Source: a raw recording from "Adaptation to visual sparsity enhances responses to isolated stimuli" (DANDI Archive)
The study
The authors use two-photon imaging of genetically targeted motion-vision neurons in living, head-fixed Drosophila watching light and dark patterns, and ask how these cells adapt to stimulus sparsity, that is, whether contrast changes are rare and isolated or dense.

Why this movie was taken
It is one of many recordings across cell types (others include Tm3 and T4/T5), collected to compare responses to different stimulus statistics; it was not chosen for what it shows and may be uneventful. Female, 2-7 days old, genotype +;UASGC6f;R19F01: Mi1 neurons, ON-pathway medulla cells, express GCaMP6f (brighter = more calcium). One optic-lobe plane. Top: fluorescence, background-subtracted, fixed contrast. Bottom: difference from each pixel's median in this clip (grey none, white brighter, black dimmer), more smoothed. One minute from 9.2 min into a 13 min recording; 195 frames, each averaging 4 raw frames at a stated 13 frames/s (about 0.31 s per frame; the file also carries a conflicting rate of 3), so faster changes are blurred. Stimuli, their times and the scale are not recorded; orientation may be rotated or mirrored. Speckle is photon noise; paired black and white edges may be tissue motion; faint stripes may be stray stimulus light. No motion or bleaching correction was added to the authors' own alignment.

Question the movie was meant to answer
Does calcium in Mi1 neurons change during visual stimulation, and if so where, when and in which direction?

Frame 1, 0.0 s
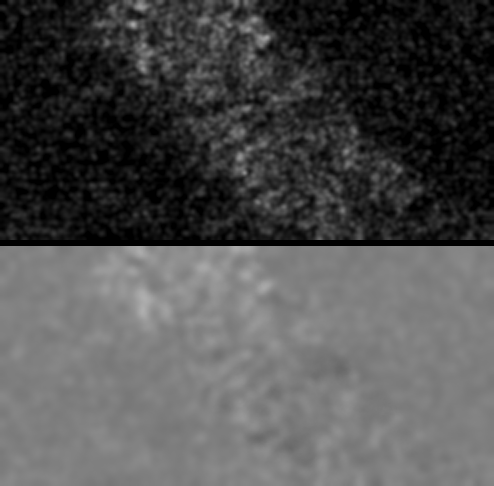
Mi1 neurons are columnar cells of the fly's medulla, roughly one per column, so side-by-side cells sample neighbouring points in visual space. In other work, light lowers the glutamate release of the lamina neuron L1, which inhibits Mi1; Mi1 then depolarises, calcium enters its terminals, and it excites the ON-motion detector T4 with acetylcholine. L1's glutamate is not the only control: GABA acting through Rdl also shapes the ON response, which survives loss of the glutamate channel GluClα from Mi1 alone (PMC6845231). GCaMP6f reports the calcium, though with a decay of some hundreds of milliseconds. The experiment asks whether this response changes when contrast steps are rare rather than dense, which would point to adaptation in Mi1 or upstream of it.

Here the Mi1 processes form an oblique band of neuropil, flanked by tissue with little signal. Mi1 has dendrites in layers M1 and M5 and outputs in M9/10 (PMC6845231), so the band probably holds several of these, with patches perhaps marking individual columns, but I cannot assign layer or column boundaries yet. Calcium appears low to moderate and uneven: processes at one end of the band sit modestly above their own clip median, while the rest is near it, with small mixed deviations. That could be a weak local response, residual calcium, or slight tissue displacement. One frame cannot separate these, and the stimulus at this moment is unknown.

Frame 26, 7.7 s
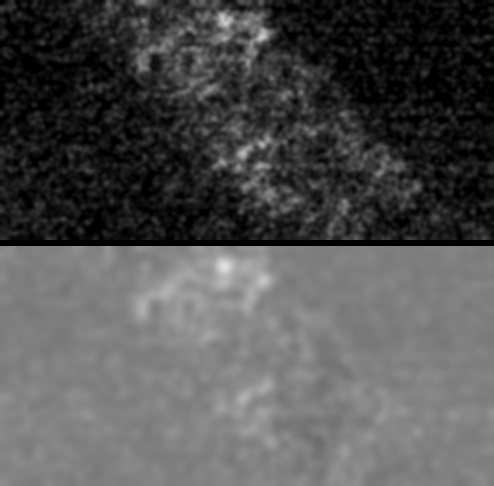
Mi1 calcium, as GCaMP6f reports it, comes in brief rises rather than building steadily, and most of them span nearly the whole band. The signal climbs to about a third above its median by 2.2 s, most strongly in the end that started brighter, and is at its dimmest by 3.7 s. It jumps again at 4.3 s, sinks by 6.2 s, and is high from 6.8 to 7.7 s, when the first end reaches about twice its median. A row of small patches along one margin of the mid-band brightens with each of these rises in the same places, so they are probably fixed arbors or terminals rather than passing noise.

One reading is that inhibition of these columns lifts and returns as light and dark pass their receptive fields, with local rises where a light step falls. However, the rises at 2.2 and 4.3 s lose half their height in about 0.3 s, which is quick for GCaMP6f, so small shifts in focal depth may shape the band-wide part. The stronger rise at the first end favours some real local calcium change, but without stimulus times I cannot call it an ON response.

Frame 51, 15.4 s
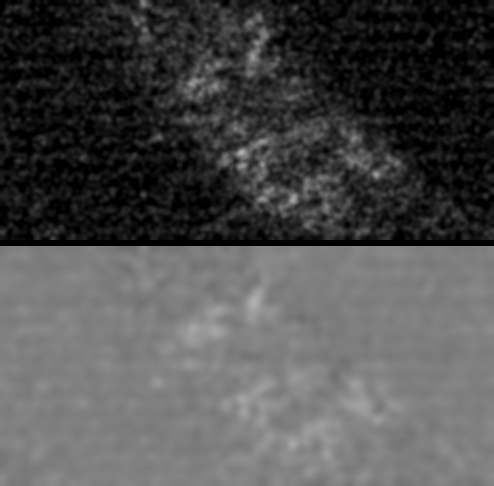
Mi1 calcium now rises in one group of processes and outlasts a brief brightening of most of the band, the first clear sign of columns acting separately. The initially brighter end dips at 9.5 s, recovers, and returns to its median by 11.7 s. At 12.3 s nearly the whole band brightens by about 60%, except the margin at the far end. The first end and mid-band lose this by 13.2 s, but the patches along the mid-band margin peak at 12.6 s at about twice their median, with a weaker rise across from them, and are largely quiet only by 14 s. A milder rise returns at 14.5–15.7 s, over the mid-band and toward the far end, while the brightest spot of 7.7 s stays quiet.

This suits GCaMP6f reporting a short depolarisation, probably when light releases these columns from inhibition. Stray-light stripes strengthen between about 11 and 12 s, so the display may have changed, but this is only a hint. At 12.3 s several thin fibres also show outside the patchy margin. They are probably fibres to Mi1 cell bodies, which would make this the distal face of the medulla. Their brightening suggests a better focus helped the band-wide part, though not the slower decline of the patches.

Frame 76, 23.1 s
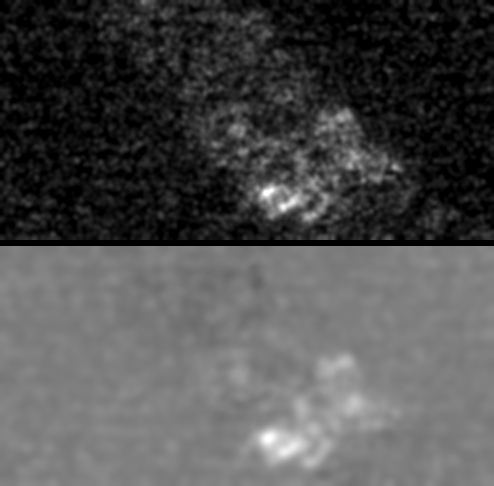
Mi1 calcium now climbs strongly in one restricted group of processes in the far half of the band, the clearest local rise so far. The 15.4 s rise is gone by 16.6 s, and the far half shows only a small rise at 18.5 s. At 19.7–20.0 s most of the band brightens together by about half, again without the far end, and loses this within 0.3–0.6 s. A strip crossing the far half then brightens by 21.2–21.5 s, fades by 22.2 s, and a second, partly different set of far-half arbors rises to about two and a half times its median at 23.1 s, with a second group raised at the opposite margin. The first end meanwhile sits about a third below its median, so this is not whole-band brightening.

The strip could be one set of neighbouring columns, with each margin holding arbors from a different layer. Because it rises, fades and rises again, separate light steps on neighbouring columns fit better than one slow build-up. The pulse near 20 s collapses very fast for GCaMP6f and brings out thin fibres beside the band, so a focus change probably contributes to it. The dimmer end may have seen darkness, or inhibition from neighbours.

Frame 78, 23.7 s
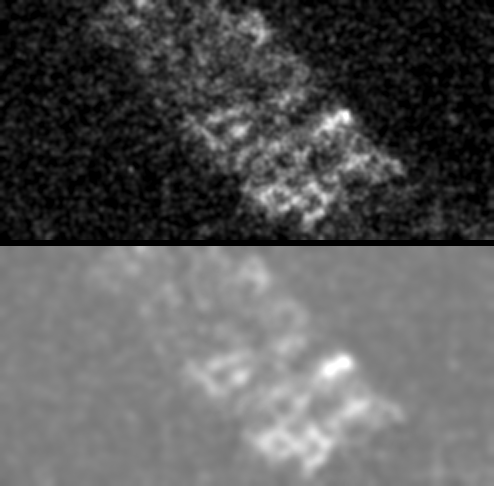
Mi1 calcium stops being confined to one group of columns and rises across nearly the whole band within about 0.6 s. The processes that led the rise at 23.1 s lose their brightest spots, while calcium around them evens out along the margin. At the opposite margin a compact group climbs through 23.4 s to more than three times its median at 23.7 s. Mid-band patches join at 23.4 s, and the first end moves from below its median to well above it by 23.7 s.

This order, far half first and first end last, could reflect light reaching neighbouring columns in turn, as with a moving edge, or a local ON step followed by a broader one. Fading of the leading spots fits GCaMP6f decay after their input weakens. However, the late broad rise also brings finer, sharper texture, small changes in patch shape, and brighter fibres beside the band, so a shift in focus may contribute. It is less likely to explain the earlier, unequal rises.

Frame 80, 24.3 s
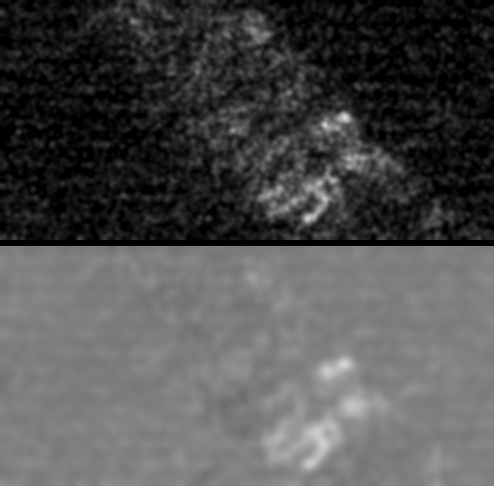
Mi1 calcium narrows again to the far-half strip, as the broad rise collapses almost as fast as it came. By 24.0 s the first end and the mid-band patches have lost about half or more of their gain, and by 24.3 s they sit near their clip median, with a small part of the mid-band slightly below. The far-half processes fade too, but more slowly: the compact group, the arbors at the opposite margin and a patch between them all remain at one and a half to two times their median.

So the signal seems to have two parts: far-half columns active since about 23 s, and a band-wide pulse lasting under a second. The strip's columns probably still receive ON drive, or carry more calcium left to clear. The first end loses half its gain in about 0.3 s; in a Mi1 recording from another fly of this dataset, regular band-wide pulses took about 0.6–0.8 s to fall by half. So focus may explain much of this pulse, as the smeared texture at 24.3 s also suggests. That weakens my earlier suggestion of light reaching columns in turn, while supporting real local calcium in the strip.

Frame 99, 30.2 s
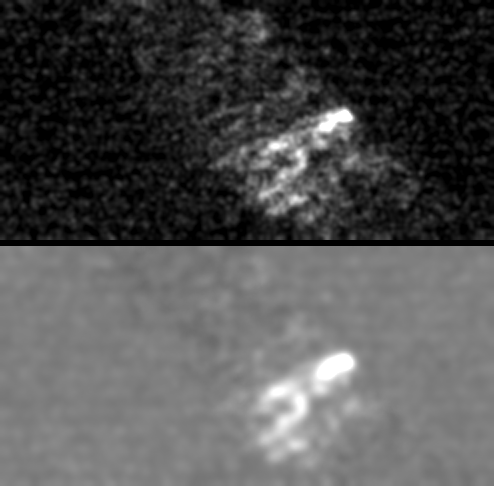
Mi1 calcium now surges in one narrow set of processes, the strongest local response so far. The strip's earlier activity did not last. A second band-wide rise at 24.9–25.5 s, strongest at the first end, was gone by 26.2 s, and a third at 26.8 s, with the compact group again at more than twice its median, was largely gone by 27.4 s. The compact group alone kept a small excess until about 28.3 s, and was almost quiet from 28.6 to 29.2 s. It then brightens abruptly at 29.5 s and reaches about four times its median by 30.2 s, joined by a thin process across the band to branched arbors near the other margin, while the first end lies below its median.

This continuity supports columns running across the band, with the bright groups probably arbors of one or a few Mi1 cells in different medulla layers. If the fibres seen at 12.3 s lead to cell bodies, the compact group is on the proximal side, where Mi1 outputs lie. The branched arbors lie nearer mid-band than those active at 24.3 s, so partly different columns are probably responding. A local light step relieving inhibition would fit. Focus cannot easily explain so confined a rise. Stimulus timing remains unknown.

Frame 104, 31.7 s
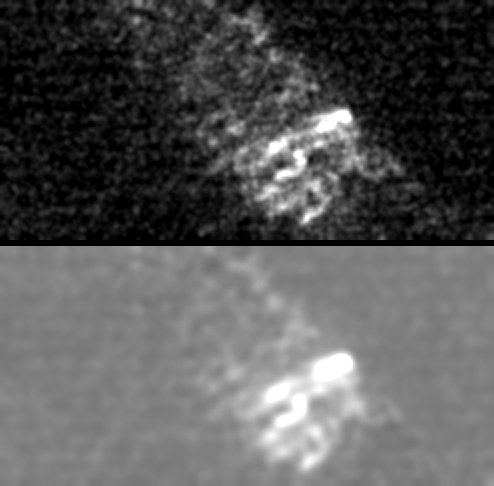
Mi1 calcium stays high in the columns that surged at 30.2 s and builds in their neighbours, so this is a sustained local response rather than a brief pulse. The compact group at one margin, the thin process across the band and the hook-shaped arbors opposite remain bright in every frame for 1.5 s. From 30.5 s, arbors just toward the far end brighten too, and by 31.7 s they form a clear looped cluster. Because a single short depolarisation would have faded noticeably from GCaMP6f by now, these cells are probably still receiving drive, either from maintained light or from repeated ON steps. Clipping of the brightest group hides any slow decline that would suggest adaptation.

The recruited neighbours could reflect light spreading to adjacent points in visual space. At 31.7 s much of the mid-band and first end also rises weakly, with finer texture, so focus may contribute to that part, but not to the persistent local signal.

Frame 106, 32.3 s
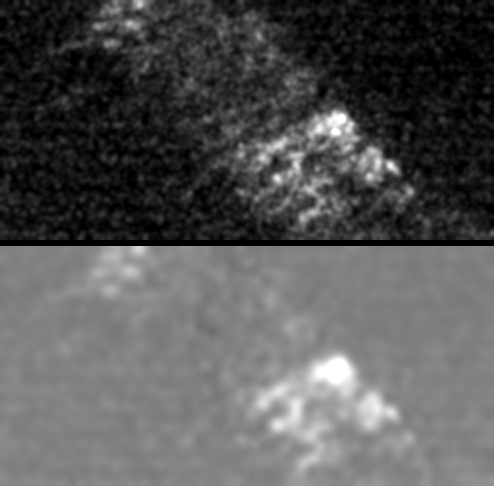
Mi1 calcium begins to fall in the columns active since 30.2 s, while other arbors rise. The compact group, hook-shaped arbors and looped cluster are still strong at 32.0 s, but by 32.3 s the hook and loop have dimmed sharply. The compact group has partly come out of clipping, breaking into spots, so its decline is now visible. A neighbouring group along the same margin, toward the far end, climbs over both frames to about three times its median. Patches at the first end appear by 32.0 s and persist, although the mid-band, nearly twice its median at 32.0 s, has lost most of that by 32.3 s.

Light leaving some columns and reaching the next would explain this, with inhibition returning to the first set. Adaptation could also lower the response, but needs stimulus times to test. However, nearly every region dims together at 32.3 s and thick arbors give way to finer threads, so a focal shift probably contributes, swapping some processes into the plane and others out.

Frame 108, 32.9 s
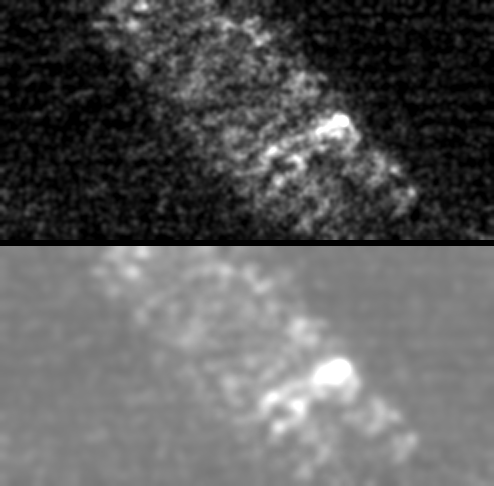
Mi1 calcium stays high in the compact group that surged at 29.5 s, while the arbors across the band recover only in part. After the dip at 32.3 s the compact group is solidly bright again at 32.6 and 32.9 s. The hook-shaped arbors and the thin process stand out again at 32.9 s but regain only about 40% of what they lost, and the looped cluster regains almost nothing. So the drop at 32.3 s probably combined a brief focus change with a real decline in the arbors on the fibre-bearing side. The far-end group on the compact group's margin peaks at 32.6 s and is clearly dimmer by 32.9 s, though a small patch at its outermost edge persists.

The compact group has now stayed bright for over 3 s, which suggests continued or repeated ON drive. In other work Mi1's response to a maintained light step settles to a plateau within 2 s rather than ending (PMC6845231), so steady light is possible. Meanwhile the mid-band and first end rise to about twice their median, including a marginal patch beside the compact group. This could be a broader light response, although the finer texture again allows a focal shift.

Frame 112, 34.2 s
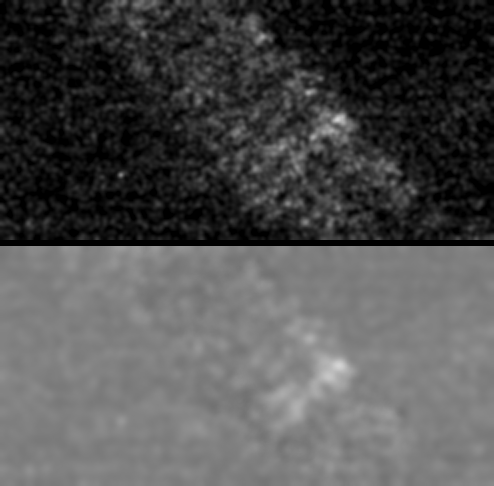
Mi1 calcium in the compact group now runs down, ending a response that stayed above half its peak for about 4 s, from 29.8 to 33.8 s. The hook-shaped arbors and the thin process lose most of their contrast by 33.2 s, while the compact group shrinks more gradually, to a small bright core at 33.8 s. By 34.2 s only that group and a faint trail toward the hook remain raised. Loss of ON drive, with inhibition returning, would leave GCaMP6f decaying like this; adaptation during maintained light could look similar. The compact group may outlast the hook simply because it held more calcium.

The rest of the band moves the other way at first. The mid-band climbs to about two and a half times its median at 33.5 s, its highest so far, and the marginal patch beside the compact group to about four times, while the compact group is already falling. That opposition argues for separate calcium changes, perhaps a broader light response. Most of this is then lost by 34.2 s. The blurred, band-wide dimming and the hook's partial return at 33.8 s suggest focus exaggerates the fall.

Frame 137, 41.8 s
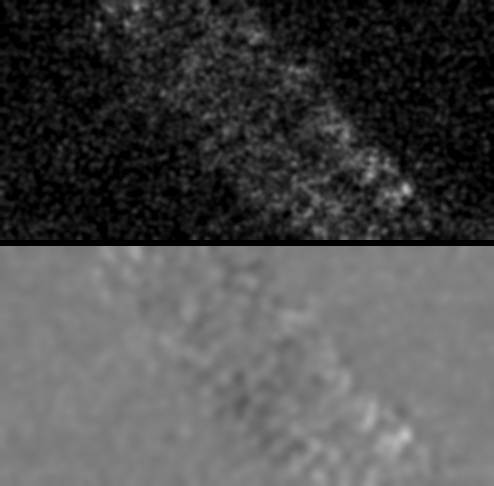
Mi1 calcium now comes in short episodes, some confined to the far half and some reaching most of the band. The long response clears by 35.4 s. At 35.7–36.0 s the whole band brightens by over half and the compact group reaches nearly three times its median. As this fades, the raised signal passes along the compact group's margin: the neighbouring group peaks at 36.0 s and the far-end group at 36.6 s. From 38.5 to 40.0 s the compact group is again at about twice its median, with weaker arbors across the band, while the first end stays below its median. It fades by 40.6 s, when arbors farther toward the far end are brighter. At 40.9–41.2 s the band brightens once more, strongest at the far-end margin, and by 41.8 s little else remains raised.

The passage at 35.7–36.6 s suggests light reaching successive columns, by a moving edge or separate local flashes. The 38.5–40.0 s episode is local and lasts 1.5 s, so focus explains it poorly. The two band-wide rises are briefer and sharpen the texture, so focus may add to them. The compact group's return shows that its earlier run-down was not a lasting loss of responsiveness, though brief adaptation remains possible.

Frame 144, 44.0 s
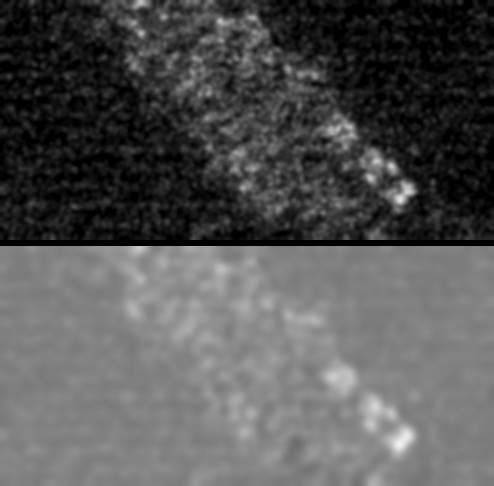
Mi1 calcium rises together in three evenly spaced arbor groups along one margin of the far half, after a short lull. The middle-most group, probably the compact group of earlier notes, flares at 42.2 s as the far-end patches weaken. All three fade to near median by 42.8 s. At 43.1–43.4 s the mid-band and first end rise by up to about half, most at the margin beside the compact group. This is gone by 43.7 s, when the two far-end groups brighten clearly while part of the mid-band lies below its median, and the compact group joins by 44.0 s.

Their spacing suggests arbors of neighbouring columns in one medulla layer, relieved of inhibition at nearly the same time. The order now runs from the far end inward, opposite to 35.7–36.6 s, so a single repeated sweep is unlikely. Arbors across the band stay weak, perhaps lying out of plane. The broad first-end and mid-band rise at 44.0 s may partly be focus.

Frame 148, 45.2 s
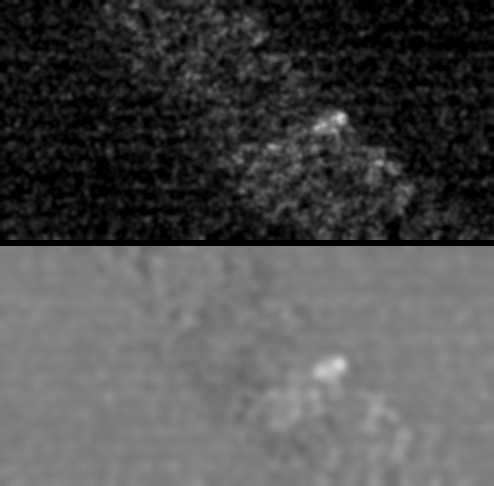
Mi1 calcium shifts inward along the margin, from the two far-end arbor groups to the compact group, and then falls. The far-end groups are strongest at 44.0–44.3 s and decline unequally. The compact group keeps building to an intense core at 44.9 s, then loses much of it by 45.2 s. Arbors across the band rise with it from 44.3 s and remain weakly raised, so they were not simply out of plane as I suggested; they probably belong to the same or adjacent columns.

Light steps reaching these columns in turn, each lifting L1 inhibition, would fit. A simple inward sweep fits less well, because a marginal mid-band patch beyond the compact group peaks earlier, at 44.3 s, and is nearly gone by 44.9 s. The first end fades and the mid-band dips slightly below median while the compact group climbs, which argues against focus alone and would allow darkness or surround inhibition there. The joint dimming at 45.2 s may be partly focal.

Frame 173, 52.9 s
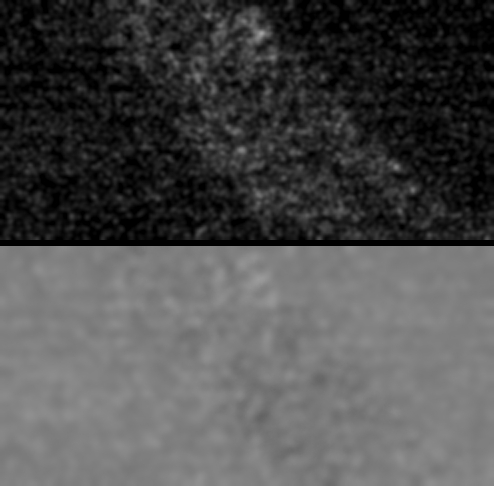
Mi1 calcium drops to a low level and mostly stays there, the longest quiet stretch since the strong local responses began. The compact group is back at its median by 45.8 s, within about a second of its bright core at 44.9 s, a fall that GCaMP6f could follow once drive ends. Much of the band then lies a quarter to a half below median until 48.6 s. The clearest broader return is at 48.9–49.5 s, when the first end recovers to its median and arbors on both sides of the far end rise modestly while the centre of the far half stays low. This is lost by 50.5 s, and a slight rise confined mainly to the first end follows at 52.0–52.6 s.

These columns are probably seeing darkness or few light steps, so that Mi1 stays inhibited. Adaptation could also quiet them, but without stimulus times absent input is as likely. Fine paired edges at 47.7 and 50.5 s indicate slight tissue movement, so part of the dimming may be focal; some slow bleaching is also possible.

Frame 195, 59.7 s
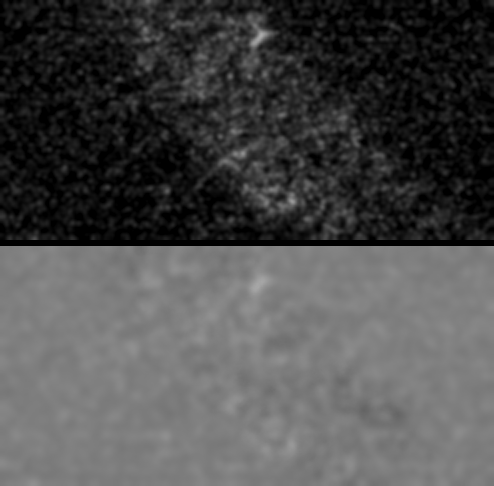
Mi1 calcium stays low overall, with two weak, brief rises. The first end rises from 54.2 s to nearly one and a half times its median at 54.8 s, with a smaller rise in patches along one mid-band margin, and both are gone by 55.4 s. At 56.0 s a second rise is broader: first end, mid-band and part of the far half, including the compact group, rise by a third to a half, while the far-end margin stays at or below its median. It fades unevenly, and by 58.8 s most of the band is below median. Modest light responses would fit, and the compact group's slight rise shows these columns are not silent. Reduced responsiveness remains possible but cannot be tested without stimulus times.

At 59.7 s a small forked process at the first end and arbors near one far-half margin brighten slightly, while the opposite margin stays below median. A thin neurite leaving the band, faint at 58.5 s, is now distinct; it leaves the same margin as the fibres seen at 12.3 s, so it is probably a fibre leading to a Mi1 cell body. Its sharpness suggests focus has shifted, so this last rise is only weak evidence of new calcium entry.

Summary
Mi1 neurons relay light increments through the fly's medulla, roughly one per column. In other work, light reduces L1's inhibitory glutamate, and GABA acting through Rdl also shapes the response (PMC6845231); Mi1 depolarises, takes in calcium and excites T4. Here GCaMP6f shows two patterns. Brief rises, mostly under a second, spread over most of the band throughout. Local rises come in changing far-half groups: at 12.3–13.5 s, 21.2–21.8 s and 23.1–24.3 s, then the strongest from 29.5 s, when a compact marginal group, a thin process across the band and arbors opposite brightened. The compact group stayed above half its peak for about 4 s, while neighbours and then the whole band rose before all faded by about 34 s. Between 35.7 and 45 s, shorter episodes involved the compact group and far-end arbors in varying order. After 46 s calcium was mostly low, with weak rises. Local light steps relieving inhibition would fit the local pattern, but the stimulus is unknown.

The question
Partly answered. Mi1 calcium does change during the recording, mainly by rising above the clip median and returning. The clearest rises are in far-half processes at 21.2–24.3, 29.5–34, 35.7–36.6, 38.5–40.0, 40.9–41.8 and 43.7–45.2 s. The frame at 30.2 s shows this best: the compact group is about four times its median while the first end is a fifth below. Such confined rises are hard to explain by focus alone. The brief band-wide rises are less secure: several lose half their height in 0.2–0.5 s, against about 0.6–0.8 s for regular band-wide pulses in a Mi1 recording from another fly, and fibres beside the band brighten with them. Falls below median, as at 46–48 s, are also less secure because of movement and possible bleaching. Without stimulus times, the movie cannot show that light caused the rises, separate ON responses from spontaneous activity, or test adaptation to sparsity.

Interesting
First, the compact group responded repeatedly (23.7, 29.5, 35.7, 38.5, 44.9 s), once for about 4 s. These columns may receive repeated ON steps, or sit on the plateau Mi1 shows in maintained light. I am confident of the recurrence but not of its cause. Isolated flashes of graded duration, with receptive-field mapping, would test it.

Second, arbors at the two margins brightened together, joined by a thin process, but the looped cluster and then the hook on the fibre-bearing side fell below half their peak 0.6–1.8 s before the compact group. They may be compartments of the same Mi1 cells with different calcium handling, or partly different cells. I am moderately sure of the pairing, less of the unequal decay, because focus shifts and the compact group is clipped. Single-cell labelling with fast volumetric imaging would test it.

Third, averaged over the minute, at least seven thin fibres leave the margin opposite the compact group, spread along its length, and none is evident on the compact side. They are most likely Mi1 cell-body fibres, so that margin is distal and the compact group probably lies among the proximal output arbors (M9/10). I am fairly confident of the orientation, less of the layer. A structural stack with a layer marker would settle it.

